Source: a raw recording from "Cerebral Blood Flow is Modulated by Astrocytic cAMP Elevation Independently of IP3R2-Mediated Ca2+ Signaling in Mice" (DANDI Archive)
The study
Astrocytes wrap the brain's blood vessels. The authors ask whether a rise in astrocyte cAMP changes vessel diameter, and whether this needs calcium release through the IP3 receptor type 2 (IP3R2). bPAC, a bacterial enzyme that makes cAMP under blue light, was expressed in mouse cortical astrocytes by AAV.

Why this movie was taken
It is one of many recordings collected to compare IP3R2 wild-type and knockout mice. This one is a wild-type female, about 15 weeks old, awake (session label ROI2). Somatosensory cortex is seen from above with a one-photon macroscope. Albumin-mScarlet labels blood plasma, so surface vessels are bright; astrocytes and cAMP are not shown. Left: fluorescence. Right: smoothed change from the first 14 s, -5% (black) to +5% (white), mid-grey none. Bright lines along both walls mean widening, dark lines narrowing; one bright and one dark wall is movement. Blue light: 14.2 to 15.2 s; dimming of all vessels during it is light leak. The clip is an excerpt of 89.4 s, 150 frames, about 0.6 s apart, each averaging 3 raw frames. Small sideways shifts and broad brightness changes were corrected. Slow, even brightening of vessels can come from background bleaching. Scale not recorded.

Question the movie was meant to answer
Does the diameter of any surface vessels change after the blue-light pulse, and if so, in which vessels, in which direction and when?

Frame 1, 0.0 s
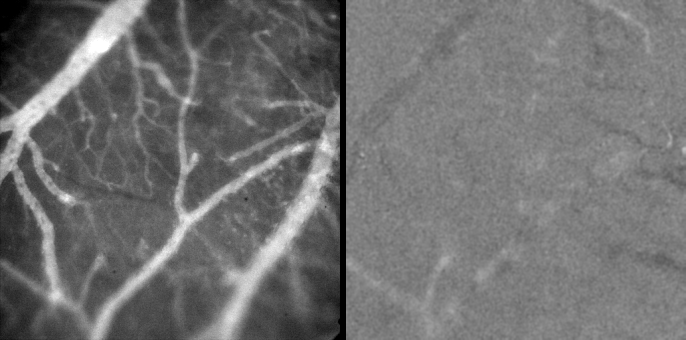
Pial vessels carry blood across the surface of this mouse's somatosensory cortex, and the albumin-mScarlet in their plasma outlines each lumen. Two wide trunks and a branched vessel between them dominate, with finer branches in between. The broad trunks are probably veins, but nothing here labels smooth muscle, so arteries and veins cannot be assigned with certainty. Arteriole diameter depends on smooth-muscle tone, set by neurons, endothelium, blood pressure, arousal and, where vessels enter the tissue, astrocyte endfeet. Veins have little contractile muscle and mostly follow pressure and flow passively.

The blue pulse at 14.2 s should drive bPAC to make cAMP in the astrocytes. The experiment asks whether that signal reaches the vessel wall and changes its tone. This animal has IP3R2, so calcium release from astrocyte stores remains available as a possible link. In other work, blue light alone can dilate vessels, so a response here would not by itself prove an astrocyte origin.

For now the vessels are at rest, before stimulation. The change map is nearly flat, with faint bright traces along a few small branches and weak dark bands near the right-hand trunk. No vessel shows a clear pair of wall lines, so these are probably small fluctuations in tone, blood content or position in an awake animal.

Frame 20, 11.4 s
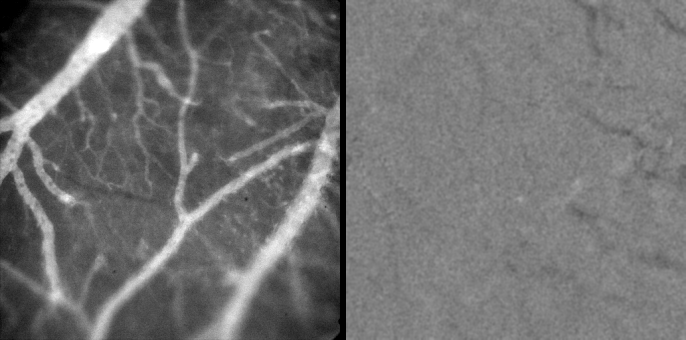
The branched vessel between the two trunks already swings around its resting calibre several times before any blue light arrives. Paired dark lines along both arms and the stem mark narrowing at 1.8 s and more clearly at 3.0 s, when the lumen is about 5% below rest. By 4.2 to 4.8 s the same walls carry bright lines, a widening of about 4%. The vessel is at rest by 5.4 s, slightly and diffusely wider from 7.2 to 9.0 s, slightly narrowed again at 10.8 s, and near baseline at 11.4 s. This is probably spontaneous smooth-muscle tone; in awake mice much of such activity follows small body movements and arousal (PMC8802326), neither of which is recorded here.

The wide trunks do not change calibre with it, which makes the branched vessel the better candidate for a contractile artery, without proving it. At 11.4 s scattered dark patches appear around the right-hand trunk without paired walls, so they are probably slight tissue movement or focus shifts. Any response to the pulse must be larger or longer-lasting than these swings of about 5% either way.

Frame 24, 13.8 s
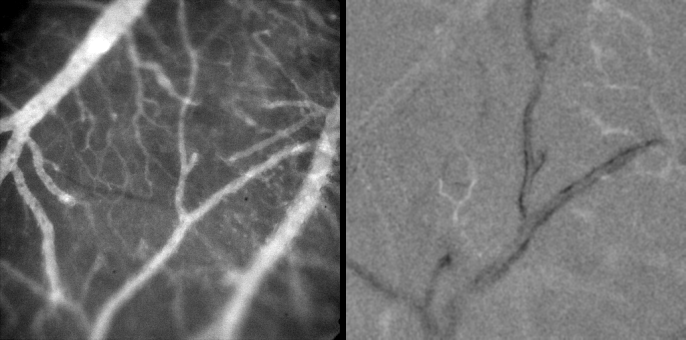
The branched vessel is narrowing just before the blue pulse, so its tone is changing without stimulation. Its walls show paired bright lines at 12.0 s, a widening of about 5% that weakens by 12.6 s. It is near baseline with faint dark traces at 13.2 s, then narrows clearly by 13.8 s, with dark lines along both walls of the right arm and the upward branch. Its connected lower branches darken too, so the whole tree acts together.

The wide trunks do not narrow. Fine vessels near the right-hand trunk brighten at 12.6 to 13.2 s, and a fine forked vessel beside the stem brightens at 13.2 to 13.8 s, which argues against early light leak or simple movement. The onset before 14.2 s also rules out bPAC as the trigger. Smooth muscle is probably contracting, perhaps with an arousal shift, though behaviour is not shown. This strengthens the case that the tree is arterial. The narrowing, between 5 and 6%, matches the one at 3.0 s, and any narrowing after the pulse may partly continue it.

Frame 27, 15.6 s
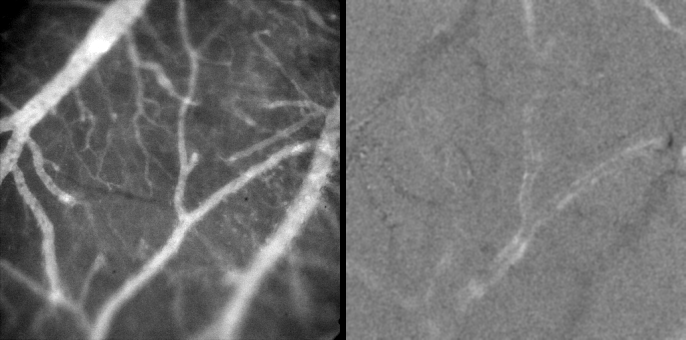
The branched vessel narrows a little further as the pulse begins, then reverses and becomes slightly wider than its resting calibre, so its smooth muscle is probably relaxing again. At 14.4 s it is about 7% below rest, with both walls dark. The general dimming of the trunks at 14.4 and 15.0 s is light leak, but leak does not narrow a vessel and the trunks keep their width, so this deepening is real. It continues a constriction that began before the light. The walls are fainter at 15.0 s, and by 15.6 s paired bright lines run along the stem near the fork, with weaker ones on the right arm and upward branch, about 4% above rest. Relaxation therefore began during the pulse.

bPAC could already be making cAMP in the astrocytes, but this widening resembles the swing at 12.0 s and follows a narrowing that preceded the light. It could be spontaneous rebound, a direct blue-light effect or an early astrocyte response; only its persistence or growth would favour a pulse-linked response.

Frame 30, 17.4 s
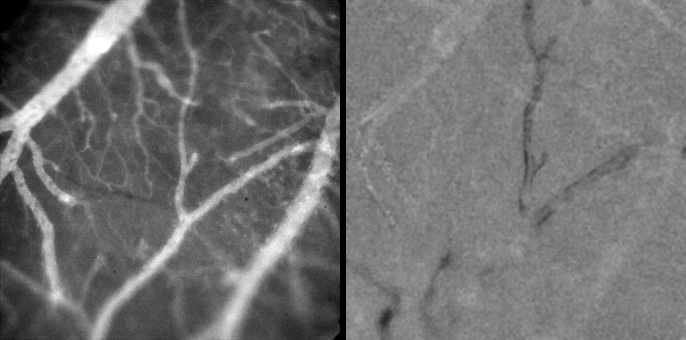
The branched vessel widens further, then swings back to narrowing within about a second, so no sustained response to the pulse has emerged by 17.4 s. At 16.2 s paired bright lines run along both walls of the stem, right arm and upward branch, about 8% above rest and the strongest widening so far. They are weaker by 16.8 s. By 17.4 s the upward branch, its side twig and the right arm are dark while the stem is near baseline, so the arms narrow more than the stem.

This repeats the widening and narrowing seen before the light, and so favours an ongoing fluctuation over an astrocyte cAMP effect, though bPAC or blue light itself could have added to the peak; in other work blue light alone dilates surface arterioles (PMC5290324). Heartbeat pulsation is an unlikely cause, because a mouse heart beats several times within each frame interval.

At 16.2 s a faint short vessel stub below the small vessels near the left trunk also loses its plasma signal within one frame and does not regain it by 17.4 s. Its neighbours stay bright, so blocked flow or packed red cells are possible; the cause is unknown.

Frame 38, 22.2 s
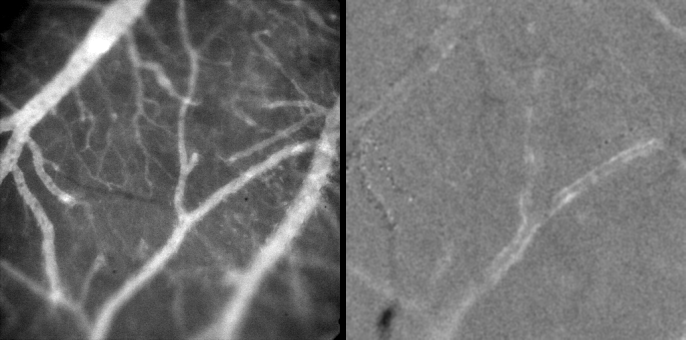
The branched vessel completes a slower swing, narrowing throughout, relaxing over about two seconds, then widening again about 7 s after the pulse. The narrowing is deepest at 18.0 s, about 7% below rest, when dark wall lines reach the stem as well as both arms. They are weaker at 19.2 s and nearly gone by 19.8 s. A slight renewed narrowing of about 2% follows at 20.4 to 21.0 s, clearest along one wall of the upward branch. At 21.6 s the stem and right arm brighten weakly while that branch is still dark along one wall. By 22.2 s paired bright lines run along the stem and right arm, about 5% wider than at rest, with a weaker trace on the upward branch.

This gradual recovery fits smooth-muscle relaxation. The new widening could be a delayed astrocyte cAMP effect, but it resembles earlier swings in size; persistence would distinguish them. The trunks show only faint brightening and keep their width.

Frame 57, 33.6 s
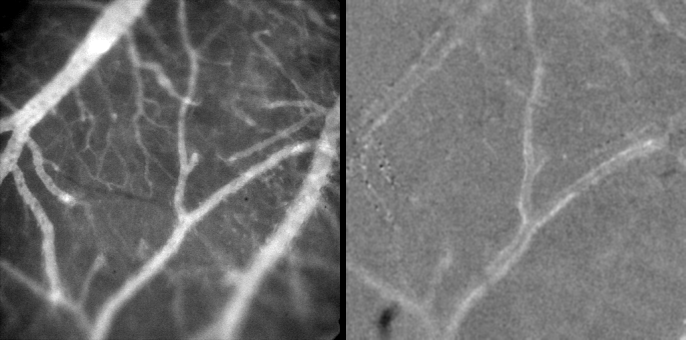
The branched vessel's widening peaks just after 22.2 s, at about 6% above rest at 22.8 s, then fades to baseline by 24.0 s. It widens weakly at 26.4 s, narrows by about 4% near 27.6 s, and then stays slightly wide for several seconds before a clearer dilation about 19 s after the pulse. At 27.6 s the upward branch, side twig and stem darken, though the right arm is dark mainly along one wall with a faint bright edge opposite, so slight movement contributes there. From 28.8 s the lumen stays at or just above rest, clearer by 31.8 s, and by 33.6 s paired bright lines run along stem, both arms and twig, with the lower connected branch brighter too. This dilation, about 6%, is no larger than those at 16.2 or 22.8 s but is more even along the tree.

Smooth muscle is probably relaxing along the whole tree. The gradual build-up fits a delayed astrocyte cAMP effect, but also another spontaneous or arousal-linked swing. The left trunk brightens near both edges without any measurable gain in width, so passive distension is not supported.

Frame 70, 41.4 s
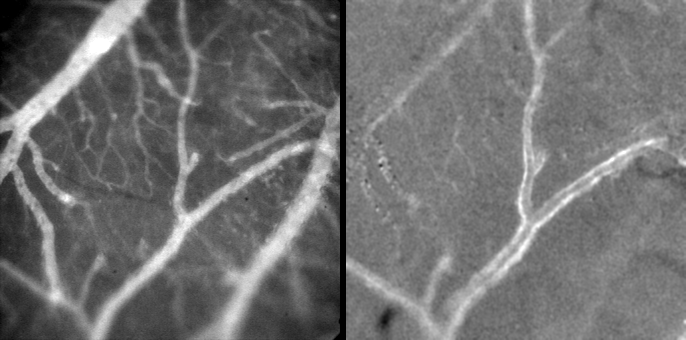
The branched vessel stays mostly wider than rest through two small cycles, then dilates more strongly than at any earlier point, reaching about 14% above rest by 41.4 s, 26 s after the pulse. It eases over about a second after 33.6 s to near baseline at 34.8 s, regains about 5% at 36.0 s and is flat again at 37.2 s. At 39.0 s the stem darkens slightly, but the right arm has one dark and one bright edge, so movement contributes there. Paired bright lines return by 40.2 s and sharpen by 41.4 s along stem, both arms and twig, with the connected lower branch brighter too.

Smooth muscle is probably relaxing along the tree. Since 28.8 s the dips have barely gone below rest, so a slow bias toward dilation underlies the faster cycles. A delayed astrocyte cAMP effect could supply it, and so could arousal. Dark patches without paired walls spread around the right trunk at 40.8 s as the tree widens, which points to tissue movement or a shift in venous plasma at that moment. The left trunk brightens mainly along one wall and does not widen.

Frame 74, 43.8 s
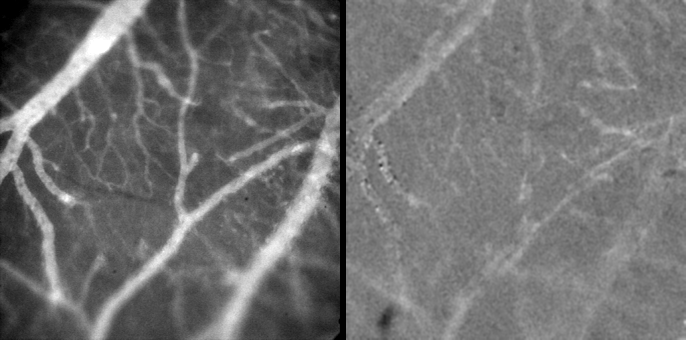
The branched vessel holds its wide calibre, about 14% above rest, for about two seconds, then loses most of it within one frame interval. Paired bright lines stay strong along stem, right arm, upward branch and twig from 41.4 to 43.2 s, slightly weaker at the end. By 43.8 s only about 3% of widening remains, more on the far right arm, with a thin trace along that arm and a diffuse one on the stem.

Loss from both walls argues against sideways movement. Losing focus would blur and broaden the lumen while dimming it, but here width and brightness fall together, so the calibre really drops. The fall of about 9% in 0.6 s is abrupt, much faster than the decline after 33.6 s. Evoked arteriole constriction elsewhere starts within about 0.3 s but takes 0.6 s to reach a quarter of its peak (PMC9481242), so smooth muscle may be helped by a sudden pressure drop; neither is measured. Astrocyte cAMP could bias the slower tone underneath, but this plateau does not establish it.

Fine vessels near the right trunk brighten from 42.6 s and stay bright, without resolvable wall pairs; more plasma or a focus shift could explain this. The left trunk brightens without gaining width.

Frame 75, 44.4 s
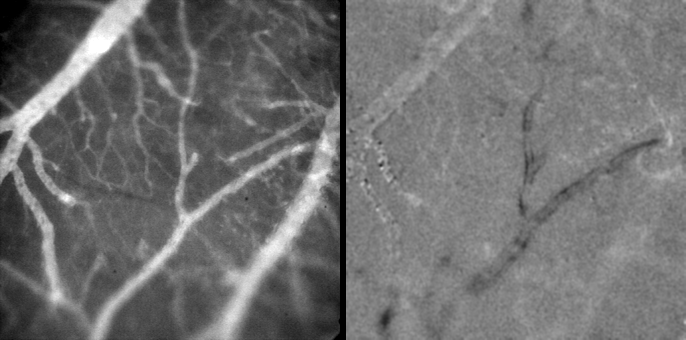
The branched vessel continues its fall past resting calibre and is now about 4% narrower than at rest, about 30 s after the pulse, so the large dilation has reversed within roughly 1.2 s. Dark lines run along both walls of the upward branch and twig and the near part of the right arm, while the stem darkens more patchily. The far end of the right arm is dark mainly along one wall, with a bright arc beside its tip, so local movement adds to the signal there.

Smooth muscle is probably contracting, but the speed and the darkening inside the right arm's lumen suggest that lower pressure or less plasma contributes. The fine vessels near the right trunk lose their brightening in the same interval, which may reflect the same shared change. The left trunk stays faintly bright and does not narrow. This swing through rest ends a stretch of about 15 s in which the tree averaged between 4 and 5% wider than rest, so any cAMP-driven bias toward dilation was temporary.

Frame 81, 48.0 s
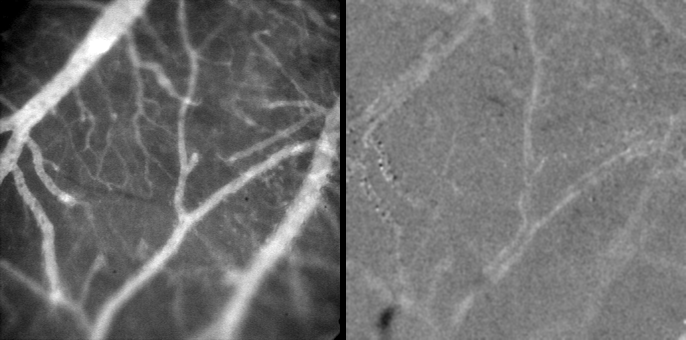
The branched vessel narrows a little further at 45.0 s, recovers to rest, then widens gently about 34 s after the pulse. At 45.0 s, about 6% below rest, dark wall lines are at their strongest along the right arm, stem, upward branch and twig. Most have gone by 45.6 s, leaving faint dark patches on the right arm until 46.8 s. Brightening then spreads from the stem and near part of that arm at 47.4 s to the whole tree by 48.0 s, a widening of about 4%.

Both phases fit relaxing smooth muscle. The recovery between 45.0 and 45.6 s is quick, but it is similar to the spontaneous widening just before the light at 12.0 s. A few vessels by the right trunk brighten as the tree darkens at 45.0 s, then fade with it, which suggests local shifts in plasma or position. At 48.0 s wall pairs are clearest on the stem, and both trunks brighten too, so plasma content or bleaching adds to the signal. The widening is far weaker than that at 41.4 s and no larger than resting swings, so a sustained cAMP effect remains unsupported.

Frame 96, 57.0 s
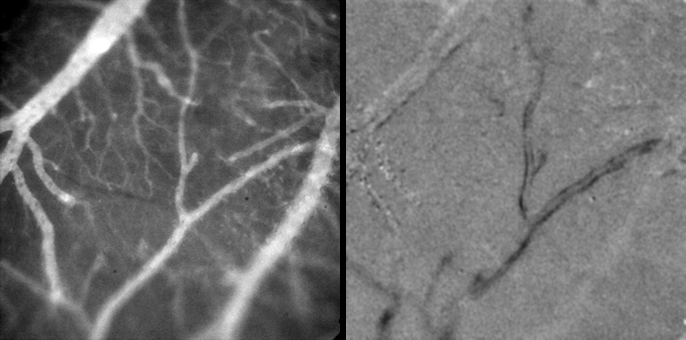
The branched vessel goes through two more narrowings with a widening between them, ending clearly narrowed about 43 s after the pulse. The widening of 48.0 s lasts until 49.2 s, then gives way by 49.8 s to a narrowing of about 5% along the right arm, stem and upward branch, deepest at 50.4 s and fading to patches at 51.0 s. Paired bright lines return along the stem by 52.2 s and by 53.4 s both arms are wider too, about 6% above rest. By 55.2 s the arms have narrowed again. They relax partly at 55.8 to 56.4 s, then at 57.0 s dark lines flank the right arm, upward branch and twig, while the stem and connected lower branches darken too, about 6% below rest.

Smooth muscle is probably contracting along the tree, perhaps through vasomotion or an arousal shift; lower plasma content could add to the stem's darkening. The left trunk has one bright and one dark wall at 57.0 s, meaning slight movement, but that cannot darken both walls of the right arm. Neither trunk clearly narrows. Swings on both sides of rest, similar in size to those before the light, give no sustained cAMP-driven change in either direction.

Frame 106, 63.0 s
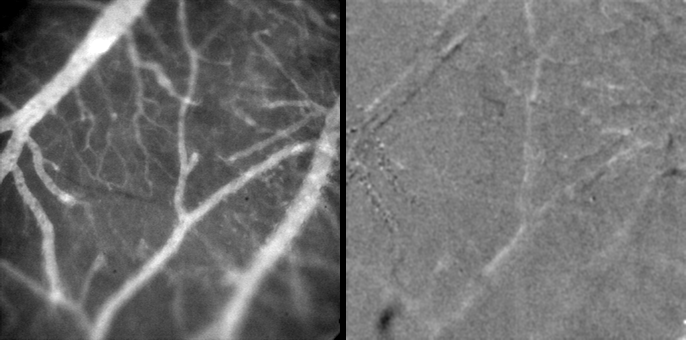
The branched vessel relaxes from its narrowing, contracts again almost as strongly, and then widens slightly about 48 s after the pulse. The dark wall lines persist at 57.6 s and have mostly gone by 58.2 s, leaving patches on the right arm, and the tree is near baseline at 60.0 s with a diffusely brighter stem. Narrowing returns in patches at 61.2 s, and by 61.8 s, about 6% below rest, paired dark lines flank both arms and the twig, with the stem and lower branches dark too. By 63.0 s they have given way to diffuse brightening and a widening of only about 3%, close to the noise, so extra plasma may add to it.

Smooth-muscle vasomotion probably drives these swings, with passive pressure changes possible on top. Fine vessels near the right trunk gradually brighten through the interval without resolvable walls. The left trunk's opposite-signed walls still indicate movement, and its width does not change. No sustained cAMP-driven change appears.

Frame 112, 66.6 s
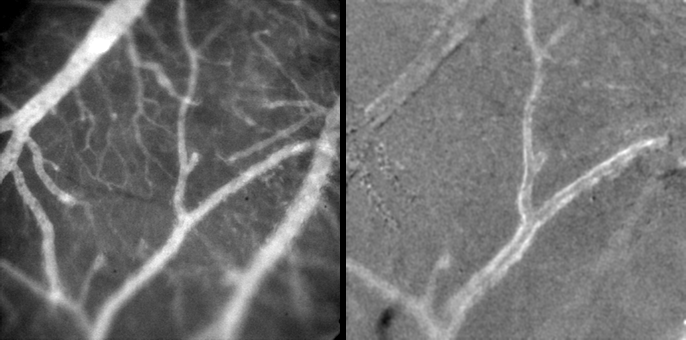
The branched vessel settles almost to its resting calibre, then dilates abruptly along its whole length, about 52 s after the pulse. The diffuse brightening of 63.0 s fades by 64.8 s and spreads weakly over the tree at 65.4 s. By 66.0 s paired bright lines flank the stem, both arms and the twig, and they strengthen by 66.6 s. The connected lower branches and the side branch high on the upward arm brighten too.

Gain at both walls means true widening, not sideways movement. Smooth muscle is probably relaxing, but most of the change comes within one or two frames, so a pressure surge, perhaps with movement or arousal, may stretch the wall as well. The left trunk still has opposite-signed walls, and the right trunk brightens only diffusely. Fine vessels beside it brighten before the dilation and fade as it begins, so some focus or position shift probably accompanies it.

A late astrocyte cAMP contribution is possible, but earlier dilations collapsed, so persistence must again decide.

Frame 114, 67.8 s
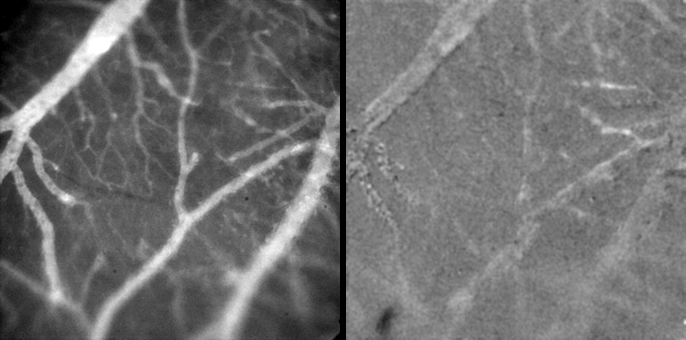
The branched vessel loses its dilation almost as abruptly as it gained it, returning nearly to resting calibre about 53 s after the pulse. At 67.2 s paired bright lines still flank the stem, right arm and upward branch, about 10% wider than at rest and only slightly weaker than before. By 67.8 s the pairs are gone and less than 4% of widening remains, with a thin trace along the right arm and diffuse patches on the stem and upward branch; the lower connected branches fade too.

This repeats the collapse at 43.8 s: a short plateau, then an abrupt tree-wide fall. Width and lumen brightness fall together, which loss of focus would not produce, so active contraction, falling pressure or both are likelier. The fine vessels beside the right trunk again brighten, starting at 67.2 s while the tree is still wide and strengthening as it falls. Small venules filling after the artery widens could do this, as could a local shift in position; without clear wall pairs, neither is established. Both trunks brighten only diffusely. A sustained late cAMP-driven dilation is again unsupported.

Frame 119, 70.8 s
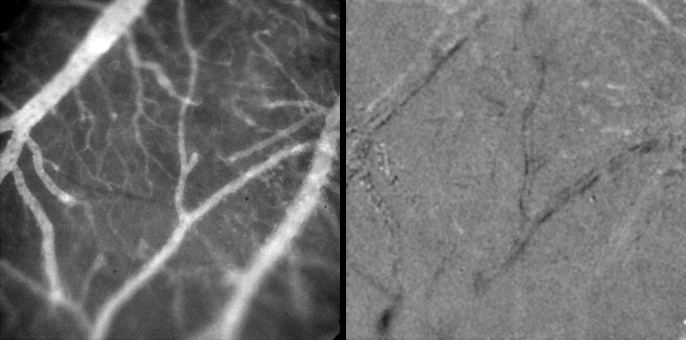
The branched vessel dips just below its resting calibre, recovers briefly, then narrows clearly about 57 s after the pulse. Patchy darkening on the stem and right arm at 68.4 s fades by 69.0 s, and a weak bright trace runs along the right arm and upward branch at 69.6 s. Darkening returns at 70.2 s, and by 70.8 s dark lines flank both walls of much of the right arm, the upward branch and the twig base, with the stem dark too.

The last step deepens over two frames and involves both walls, so smooth muscle is probably contracting, as in earlier swings. The faster flicker before it suggests pressure or focus changes on top. The fine vessels beside the right trunk fade by 69.6 s and faintly return as the tree narrows, so some focus shift or movement probably accompanies the swings. The left trunk's opposite-signed walls again indicate movement. A narrowing this soon after a dilation still argues against a sustained cAMP effect.

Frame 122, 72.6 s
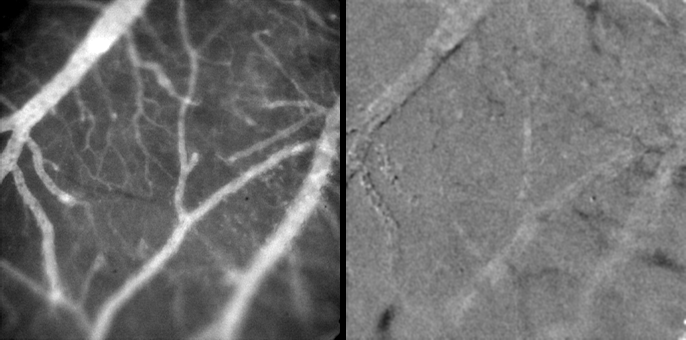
The branched vessel loses its narrowing within one frame interval and then sits slightly wider than rest, about 58 s after the pulse. By 71.4 s the paired dark lines have gone from the upward branch and stem, leaving dark fragments on the right arm. By 72.6 s the stem, much of that arm and part of the upward branch are diffusely brighter and about 3% wider. The gain is small and lacks clear wall pairs, so extra plasma probably adds to a slight true widening.

Smooth muscle is probably relaxing; the quick step at 71.4 s is similar in size to other recoveries in this vessel. From 72.0 s broad, unpaired dark patches spread around the right trunk and the arm's far end, while nearby fine vessels lose their brightening. The same combination accompanied the start of the dilations at 41 and 66 s. Such mixed local changes suggest tissue movement or a focus shift, perhaps with a body movement that is not recorded, though less plasma in deeper tributaries is possible. Both trunks brighten diffusely, and the left keeps one dark wall, so trunk dilation is not established. No sustained cAMP-driven change appears.

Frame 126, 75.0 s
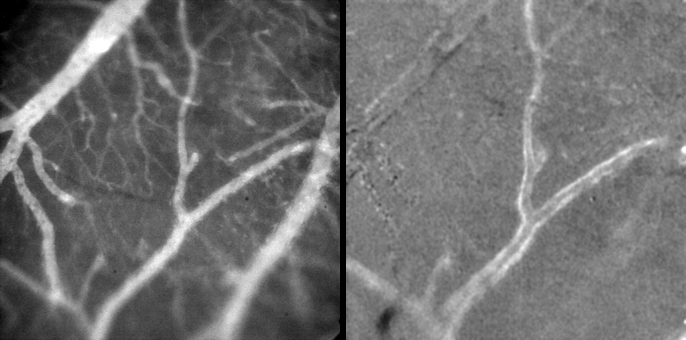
The branched vessel dilates along its whole length to about 12% above rest, about 61 s after the pulse. The stem and right arm are slightly wider and diffusely brighter at 73.2 s. Wall lines begin to emerge at 73.8 s, are paired along stem, both arms and twig by 74.4 s, and sharpen strongly by 75.0 s, when the connected lower branches and the high side branch brighten too.

Smooth muscle is probably relaxing along the tree. The main rise takes two to three frames, much as it did at 41 and 66 s, so the three large dilations share a similar time course and peak between 12 and 15% above rest. The slight widening at 72.6 s was probably the start of this one. Dark patches around the right trunk again precede it, and fine vessels there brighten at 73.8 s and then fade, so tissue movement or a shared drive such as a body movement probably accompanies it.

Neither trunk clearly widens. Large dilations recur after the pulse, but irregularly, and the short baseline cannot show whether astrocyte cAMP enlarged them.

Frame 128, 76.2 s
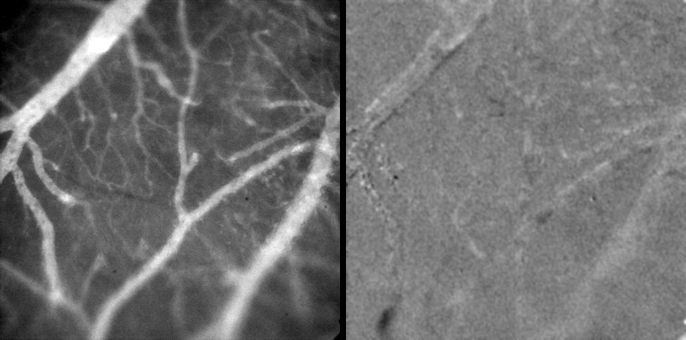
The branched vessel loses its dilation almost completely within one frame interval, about 62 s after the pulse. At 75.6 s paired bright lines still flank the stem, right arm and upward branch, about 10% wider than at rest. By 76.2 s they have gone, leaving a faint trace along the middle of the right arm and a small dark patch just beyond the fork, so the tree is within about 2% of resting calibre rather than narrowed.

All three large dilations have now ended this way, losing about 7 to 9% of diameter in one interval, faster than they rose. Width and brightness fall together, so loss of focus does not explain it; rapid contraction, a pressure drop or both remain possible. The right trunk brightens from 75.6 s and fine vessels beside it by 76.2 s, as at 67.8 s. Without wall pairs this could be plasma filling veins late or a changed focus, not proven widening. The left trunk's opposite-signed walls still mean movement. This dilation does not persist either, so a sustained cAMP-driven change remains unsupported.

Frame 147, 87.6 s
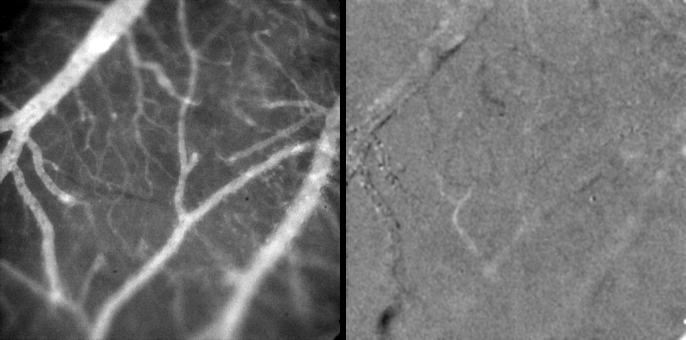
The branched vessel overshoots into a clear narrowing, widens modestly, narrows slightly once more and then settles near resting calibre, with no lasting change about 73 s after the pulse. At 76.8 to 77.4 s dark lines flank both walls of the right arm, upward branch and twig, with the stem and lower branches dark, about 7% below rest and among the deepest narrowings of the recording. By 78.0 s only patches remain. By 79.8 to 80.4 s the tree is brighter and about 4% wider, so smooth muscle is probably relaxing. A weaker narrowing of about 3% follows at 82.8 to 83.4 s. From 84.0 s the right arm is dark mainly along one wall, which fits slight movement better than constriction.

A fine forked vessel beside the stem brightens at 76.8 s, while the tree is narrow, again at 79.2 s, in a segment near 84 s, and along its forked course at 87.6 s. It did the same at 13.8 s, before the light reached the cortex. More plasma between fewer red cells could do this without dilation; its walls are too close to resolve. Neither trunk clearly widens. The tree's swings on both sides of rest still give no sustained change attributable to astrocyte cAMP.

